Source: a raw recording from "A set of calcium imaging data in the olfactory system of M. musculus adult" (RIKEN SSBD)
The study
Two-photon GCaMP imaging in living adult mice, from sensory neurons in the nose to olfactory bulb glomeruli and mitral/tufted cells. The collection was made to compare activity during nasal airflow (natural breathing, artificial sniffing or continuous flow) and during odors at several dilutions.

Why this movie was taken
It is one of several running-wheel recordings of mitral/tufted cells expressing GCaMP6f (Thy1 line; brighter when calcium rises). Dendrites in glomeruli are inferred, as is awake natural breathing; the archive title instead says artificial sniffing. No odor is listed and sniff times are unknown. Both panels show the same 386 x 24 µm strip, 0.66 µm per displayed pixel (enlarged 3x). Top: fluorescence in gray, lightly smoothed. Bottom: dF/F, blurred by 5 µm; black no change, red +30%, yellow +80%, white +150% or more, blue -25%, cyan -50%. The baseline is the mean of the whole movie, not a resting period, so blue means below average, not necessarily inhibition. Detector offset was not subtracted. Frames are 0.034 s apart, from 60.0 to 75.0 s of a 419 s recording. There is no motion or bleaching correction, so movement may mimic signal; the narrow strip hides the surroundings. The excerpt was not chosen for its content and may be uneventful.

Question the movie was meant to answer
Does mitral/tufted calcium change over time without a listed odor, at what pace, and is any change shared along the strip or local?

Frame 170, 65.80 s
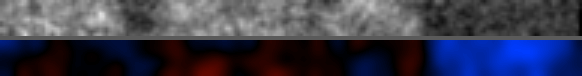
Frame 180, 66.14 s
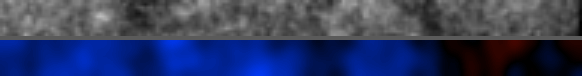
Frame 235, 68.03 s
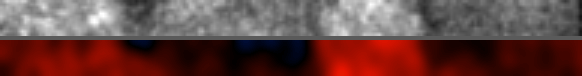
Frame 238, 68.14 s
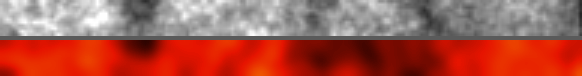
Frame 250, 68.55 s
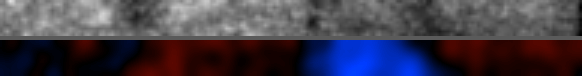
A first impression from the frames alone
The third glomerulus runs opposite to both neighbours on a 0.1 to 0.5 s scale, reversing sign more than once. Seen: at 66.83 s the first, second and fourth are strongly raised while the third is near average, and by 67.00 s it is below average while they are still above. At 67.28 s this reverses, with the third slightly above and the second and fourth below. At 67.69 to 68.03 s it is relatively high, and by 68.55 s it is well below while the second and fourth are slightly above. The edges follow the anatomical borders. A single depth or sideways shift would not easily do this. Inference: reciprocal inhibition through short-axon and periglomerular cells, or receptor inputs tuned to different airflow phases, would give such alternation.

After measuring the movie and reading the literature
One glomerulus peaks earlier and briefer than neighbours
In 15 seconds from one awake mouse with no listed odor, four neighbouring smell-processing units brighten and dim together, but one tends to rise and fade a few hundredths to a few tenths of a second earlier, so for a few frames it looks opposite to its neighbours.

The decisive tests of mechanism, namely the full recording, a breathing trace, receptor-axon imaging and interneuron silencing, could not be run. What follows concerns four glomeruli in 15 s of one movie.

The frames the first reader named are real. At 66.83 s the third glomerulus stands at +6% while its flanks stand at +67% and +80%; at 67.93 s it is +33% against -18% and -20%; at 68.55 s it is -36% against +9% and +13%. The difference repeats in separate halves of each glomerulus (r = 0.99), steps at the borders, and is not explained by in-plane motion.

'Runs opposite' is nevertheless the wrong description. All six pairs are positively correlated. In the chosen window the third shares sign with the others in 41 frames and opposes them in 12; opposition to both flanks fills 30 of 438 frames. What sets it apart is time course. It recovers before the first and second glomeruli in 6 of 6 shared dips at all seven thresholds tried, before the fourth in 5 or 6 of 6, and falls below half its peak first in 3 of 3 large events. Many leads are only about one frame, entry into dips is nearly simultaneous, and fast-band lag is zero against the first and fourth, so this is no uniform lead. An early, brief trace beside longer ones produces reversing differences without antagonism.

Tests for inhibition were mostly negative. Third-versus-flank partial correlations lie within the shift null. Removing the common mean makes negative correlations, but forces them. Two results lean the other way: slight negative lagged weights from the flanks onto the third (uncorrected p 0.024 and 0.008, tiny gain, mixed signs), and lower-than-predicted plateaus in 2 of 3 large events, reversed in the third. One-way inhibition is therefore not excluded; a reciprocal form is unsupported.

Could processing make this? The whole-movie baseline only decides what counts as above or below average, and so creates the 'sign'; the lag order does not depend on it when thresholds are relative to each trace's own range. Spatial averaging and blur mix neighbours and would reduce differences. The 15 s excerpt limits every count.

Three of three other wheel movies show brief opposite epochs, and none of their 36 pairs is negative, but a comparable early glomerulus was not found.

The nearest paper I opened, PMC7378796, already reports odor-free sniff locking with differing mitral and tufted timing. The likely source, Iwata et al. 2017, was not readable. What remains is one clear example. That the shared rhythm is breathing, and why the third glomerulus is brief, are untested.

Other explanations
1. Reciprocal lateral inhibition (about 0.12). Tests needed: silencing of interneurons, receptor-axon imaging, full recording; none could be run. For: g3 falls while neighbours still rise near 66.7-67.0 s; own-past-corrected prediction of g3 from g2 and g4 gives slightly negative summed weights (-0.06, -0.03; shift p 0.024 and 0.008, uncorrected over 12 tests, gain only 0.029 and 0.035). Against: the weights change sign within 6 lags; the opposite direction is positive and larger, so it is not reciprocal; partial correlations g2-g3 (-0.16, or +0.13 with lagged regressors) and g3-g4 (-0.16) lie inside the shift null of about +/-0.2; in odor work, suppressed M/T calcium nearly always came with reduced glutamate input (PMC8059884); strong lateral inhibition was scarce (PMC6367436). Not excluded.
2. Airflow-phase-specific receptor input: compatible with the best explanation, untested without axon imaging and breathing.
3. g3 adaptation or indicator ceiling (about 0.1): fits low plateaus, not earlier recovery. Display clipping is ruled out in practice; sensor saturation untested.
4. Motion, focus or neuropil (about 0.05): in-plane motion excluded at the measured scale; axial motion unmeasured. Out-of-focus light probably inflates the shared signal.
5. Processing: removing the four-trace mean gives -0.46 (g2-g3) and -0.68 (g3-g4), but it forces about -1/3 on average, so much of that is manufactured.

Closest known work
Nearest opened: PMC7378796 (passages): OSN glomeruli and mitral and tufted cells lock to sniffs without odor, awake and anesthetized, with diverging mitral and tufted timing. Left as new here: only a simultaneous single-episode example of one awake M/T glomerulus with a different time course from three neighbours.
PMC8059884 (passages): awake inhalation-linked glutamate latencies vary over 127 ms among glomerulus-odor pairs; little evidence for lateral inhibition. Differs: odor-evoked.
PMC6597857 (passages): mitral and superficial tufted cells differ in response duration, and a few are suppressed by clean-air inhalation. Differs: artificial inhalation, mainly odor.
PMC3610170 (passages): shared awake fluctuations follow sniffing; a figure legend says each sniff gives a small response in all glomeruli without odor. Differs: odor-focused.
PMC13116878 (passages): glomerulus-specific basal activity, partly airflow-driven. Differs: slow maps.
PMC6367436 (passages): lateral inhibition sparse, cell-type dependent.
Iwata et al. 2017: NOT opened, no PMC id found; probable source.

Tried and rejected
In-plane drift; saturation; pixel noise (split halves); common-mean removal as evidence of antagonism (forced negative); partial correlation for inhibition (within null, though the same test finds g1-g2 0.47, g1-g3 0.67, g1-g4 0.51); extra suppression (2 of 3 events at z -1.5, third opposite); lagged own-past prediction (small, mixed-sign negative weights). A uniform g3 lead over all neighbours was narrowed: g4 is an exception at one dip, and entry into dips is nearly simultaneous. Not runnable: full recording, sniff phase, axial motion, axon imaging, interneuron silencing.

